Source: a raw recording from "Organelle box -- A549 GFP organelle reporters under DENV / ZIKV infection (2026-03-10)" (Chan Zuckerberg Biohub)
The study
Live A549 human lung adenocarcinoma cells, each well carrying one GFP-tagged marker (NPM1, H2BC21, ACTB, SLC3A2 or G3BP1), were imaged in 3D every 6 hours on a spinning-disk confocal under Dengue infection, Zika infection or no infection (two wells).

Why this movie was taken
It is one of 16 fields of the Zika well (D4) with the SLC3A2 marker, collected alongside Dengue (C4) and uninfected (A4, B4) fields; nobody chose it for what it shows. Left: SLC3A2-GFP, a plasma membrane marker, as the archive's maximum projection, which may not span the cells' whole depth (gamma 0.7; brightest parts can saturate). Right: one plane of label-free phase reconstructed from brightfield. No channel reports which cells are infected. Four frames, at 0, 6, 12 and 18 h after the first; filming began a few hours after virus was added, dose not given. Scale 0.353 µm per pixel. Cells can move, divide or detach unseen between frames. No bleaching, drift or focus correction was added; fields of one well may overlap and are not independent replicates.

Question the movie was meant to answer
Do the number, shape and arrangement of cells, their SLC3A2 signal or their phase appearance change over 18 h in a Zika-exposed well, and if so how?

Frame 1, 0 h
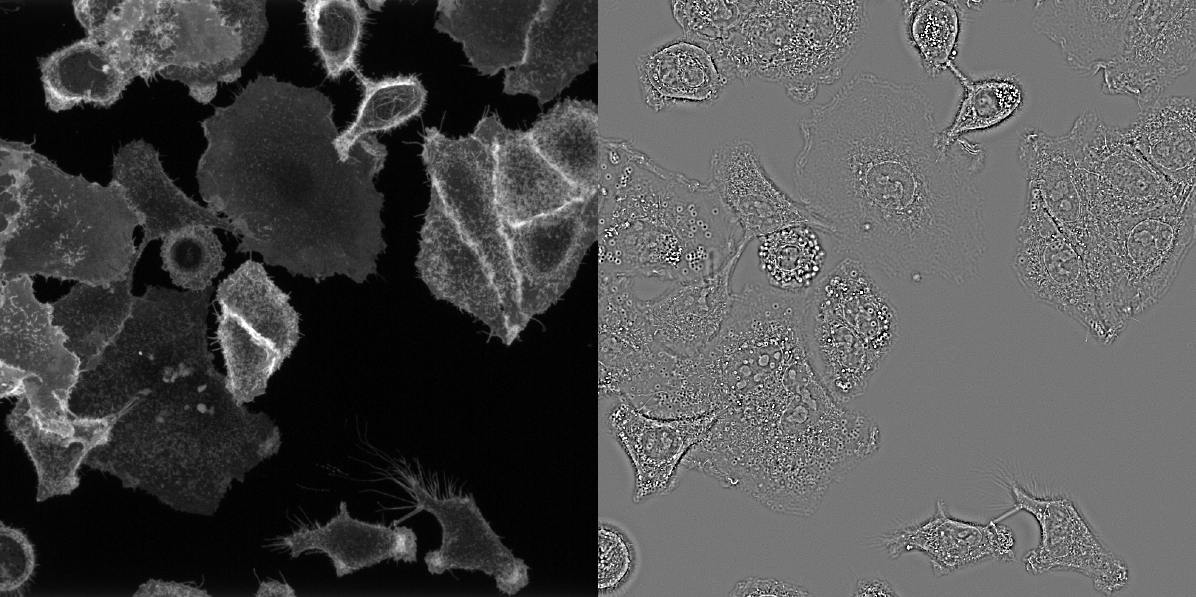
These A549 cells, derived from human lung adenocarcinoma, carry GFP on SLC3A2 (CD98hc), a single-pass glycoprotein that brings amino-acid transporters such as LAT1 to the plasma membrane and also associates with β1 integrins. The marker therefore outlines the cell surface. Zika enters by endocytosis and replicates on ER membranes; in other work, A549 infection leads to rounding, death and detachment, often starting about a day after infection [PMC9431523]. The experiment asks whether such changes appear over 18 h.

At this early stage the culture is sparse and mostly attached, as single cells and small islands. SLC3A2 lies at the surface and picks out short microvillus-like projections. Cell contacts are bright, most of all between two granule-packed neighbours near the centre and clearly in the right-hand island, probably because two membranes stand side by side there. Very flat cells are dim, which may reflect thinly spread membrane or less protein. Two compact cells share a thin bridge, possibly daughters of a recent division, while the lower pair trails long fibres, probably retraction fibres left by a withdrawing edge.

One rounded cell and the neighbouring pair are packed with refractile granules, probably lipid droplets or vacuoles, and a large spread cell on the left holds ring-like vesicles. The large dim cell below already has several nucleolus-like bodies grouped as if in more than one nucleus or lobe, and a few SLC3A2 patches near them. Stress, normal variation or infection could explain these, and no channel identifies infected cells, so this frame serves as the baseline.

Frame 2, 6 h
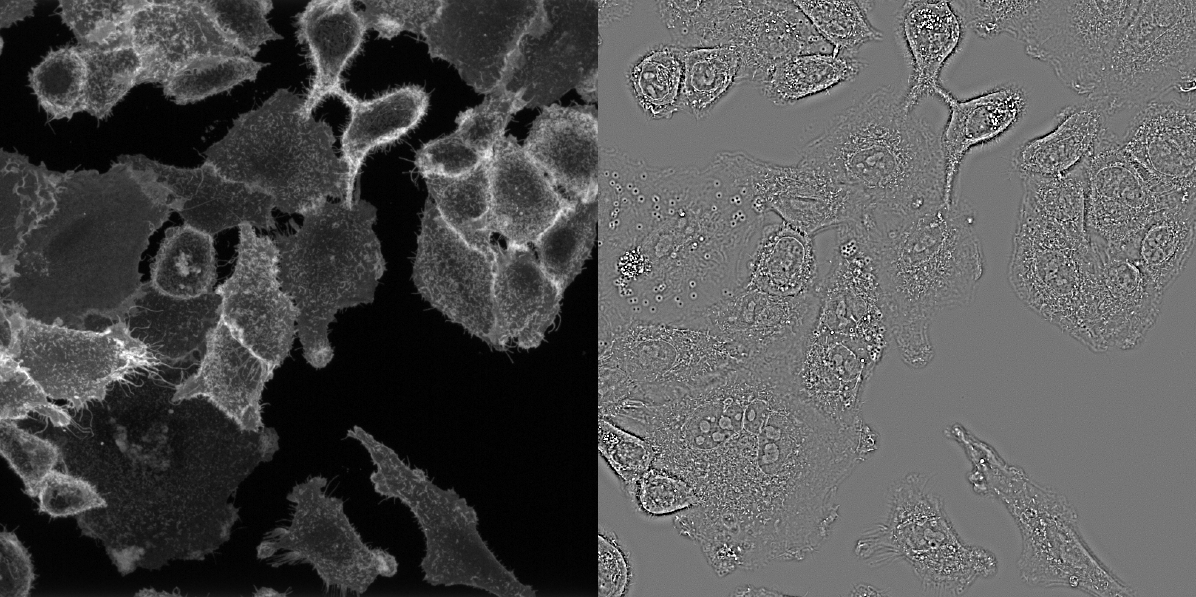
The culture is still growing and moving, with no sign of widespread cell death. The right-hand island now holds more, smaller cells in about the same area, and two smaller cells occupy the place of the broad central cell. Two compact cells also sit side by side where one rounded cell stood at the upper left, and two replace the angular cell at the lower left. Division probably explains most of these, although no mitosis was caught and neighbours could have moved in. The lower pair has separated and lost its long fibres, one cell stretching out, which fits active migration.

The granule-packed round cell appears to have flattened and lost much of its granularity, so its earlier state was probably not terminal. It now shows an SLC3A2 cluster near its centre that it lacked before; the large dim cell below, which already had a few patches, shows a broader cluster over its nuclear region. These could be endosomal or Golgi pools, or folded surface membrane. The left spread cell keeps its ring-like vesicles, now more widely scattered. Infection cannot be inferred from these cells alone.

The bridged pair is still joined after 6 h, making an adhesive contact more plausible than a recent division bridge.

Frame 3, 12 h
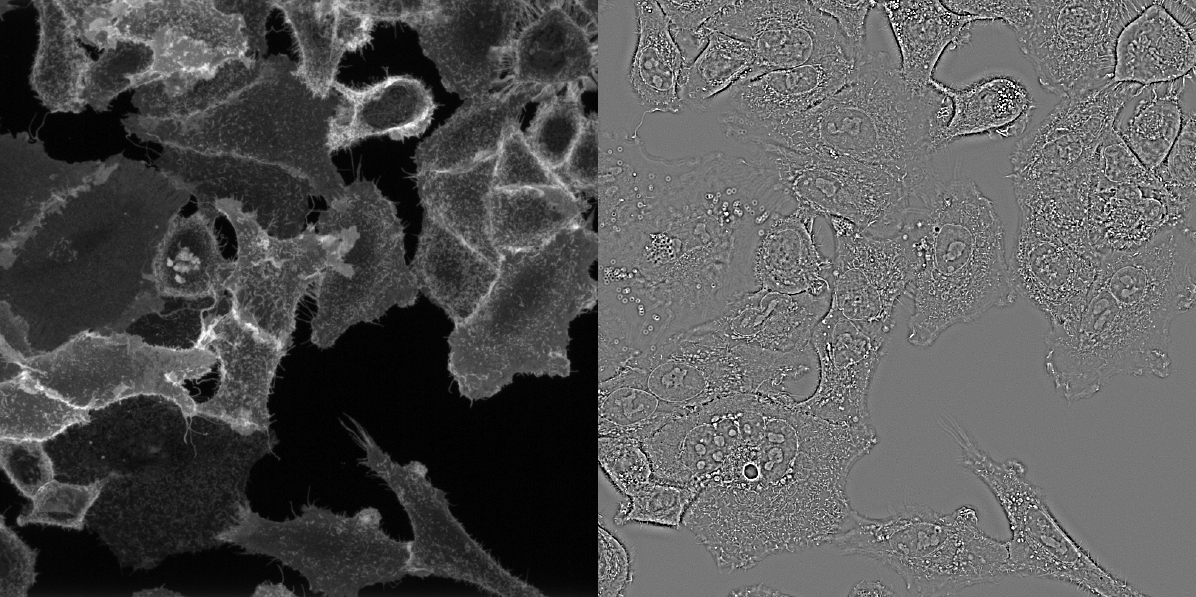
The cells mainly spread, migrate and remake contacts over this interval, with no widespread rounding or loss. The right-hand island flattens and pushes a broad lamella into open space, while SLC3A2 still marks straight, bright junctions, so the cells advance while remaining attached; the leading cell shows two nuclei with no SLC3A2 junction between them, so it is probably binucleate. Above the island one cell has contracted into a compact body held by radiating SLC3A2-lined fibres, as a cell does when it rounds for division or withdraws its edge. The central dim cell has moved close to that island, and a neighbour's ruffled membrane appears to overlap it. One bridged cell has withdrawn its long tail, and the separated lower pair touches again, so its contacts are reversible.

Internal changes differ between cells. The formerly granular round cell stays attached, but its SLC3A2 cluster has grown brighter and resolved into several bodies, probably endosomal or lysosomal, though surface folds remain possible. The large dim cell below has lost its cluster. Its rounded bodies were present from the start and lie inside oval envelopes, so they are probably nucleoli of several nuclei or lobes; what is new beside them is a single vacuole-like body about 5 µm across, with granules around it. Either could occur without infection. The left spread cell shows fewer ring-like vesicles, arguing against progressive vacuolation there.

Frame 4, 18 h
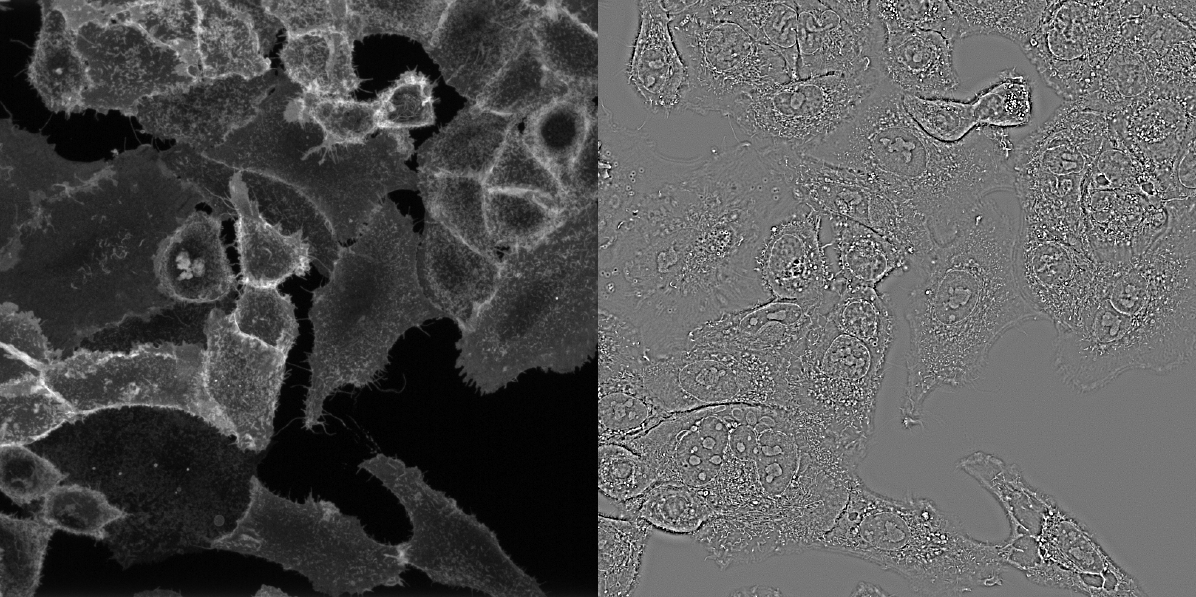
Most cells keep spreading and probably dividing, still without widespread rounding or loss, but a few now develop what look like large vacuoles. One cell of the lower pair gains several clear-edged compartments around its nucleus, up to roughly 9 µm across and not outlined by SLC3A2, so they are probably internal. Two smaller ones, about 4 µm, appear at a junction inside the right-hand island and could instead be gaps between cells. Zika is known to swell the ER into such vacuoles [PMC6971992]. Similar but more numerous compartments arise by 12 to 18 h in two other fields of this Zika well and are not evident in three uninfected fields, where single vacuole-like bodies are rare. An infection effect is therefore plausible, but no channel shows that these cells are infected.

Where the ruffled cell overlapped its neighbour, two smaller cells with separate nuclei now lie above the lower cell, making three where there were two; an unseen division is likely, though a neighbour could have moved in. The overlap has gone, and the central dim cell has enlarged, almost closed its gap with the right-hand island and left a narrow, fibre-bearing tail, consistent with migration. The contracted cell above the island has gone and flat cells fill its place. The bridged pair's compact cell is now a two-lobed form with a nucleus-like body in each lobe, favouring two cells.

The large dim cell below has lost its vacuole-like body and keeps its oval regions with nucleolus-like bodies, arguing against progressive vacuolation there. The formerly granular cell keeps its SLC3A2 cluster.

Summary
SLC3A2 (CD98hc) carries amino-acid transporters to the cell surface and associates with β1 integrins, so here it traces microvilli, ruffles, fibres and cell contacts. At 0 h the A549 cells form sparse islands, and several hold many granules or vesicles. By 6 h the right-hand island and two places on the left contain more, smaller cells, probably through unseen division, and the lower pair has separated and lost its long fibres. By 12 h that island extends a broad lamella while keeping bright junctions, one cell above it has contracted on radiating fibres, and the lower pair touches again. By 18 h cells cover about 76% of the field, up from 56%, and the central migrating cell reaches almost to the island. SLC3A2 stays mainly at the surface throughout, bright at contacts and dim in very flat cells. The granule-packed round cell flattens and survives with an internal-looking SLC3A2 cluster. At 18 h one lower cell holds several clear-edged, vacuole-like compartments, and two small ones lie at an island junction. Widespread rounding or loss never appears.

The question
Partly. Across all four frames the cells change in number, shape and arrangement: they spread, move, exchange contacts and probably divide (0 to 6 h in the right-hand island and on the left, 12 to 18 h near the centre), although migration into the field could add cells. The uninfected fields examined spread similarly. SLC3A2 keeps its surface pattern; its mean signal per cell-covered area falls about 10% from 6 to 18 h. Two other Zika fields fall about 17% and 5% while three uninfected fields rise about 3 to 11%, but cell spreading, bleaching and the projection could contribute and fields of one well are not independent. Phase changes are cell-specific: granules and ring-like vesicles decline in some cells, perhaps as droplets are used or cells flatten, while clear-edged compartments appear at 18 h. Similar compartments are more abundant in two other fields of this well and not evident in the three uninfected fields, which fits a Zika effect without proving one, because infected cells are unidentified and only one Zika well was filmed.

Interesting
1. Clear-edged compartments appear at 18 h in one lower cell and at an island junction. Zika can swell the ER into large vacuoles before paraptosis-like death [PMC6971992]; endosomal swelling, stress or, at the junction, an intercellular gap are alternatives. Confidence that they appear is good, in the cause low to moderate. Test: ER and endosome markers with viral-antigen staining, counted blind in infected and uninfected wells, with later frames to see whether these cells die.

2. One cell holds a bright SLC3A2 cluster from 6 to 18 h. This could be retained endosomal or lysosomal protein, or folded surface membrane above the nucleus. Persistence is clear, location uncertain; bright internal patches also occur in uninfected wells, so infection is not required. Test: inspect the z-stack, then label surface SLC3A2 with antibody and co-stain LAMP1 and Rab11.

3. The large dim cell appears to have several nuclei or lobes, with nucleolus-like bodies already visible at 0 and 6 h. Failed cytokinesis or fusion, probably before filming, could explain it. Confidence is moderate. Test: DNA stain and earlier, frequent imaging; integrate SLC3A2 in 3D to learn whether its dimness reflects less protein or thin spreading.

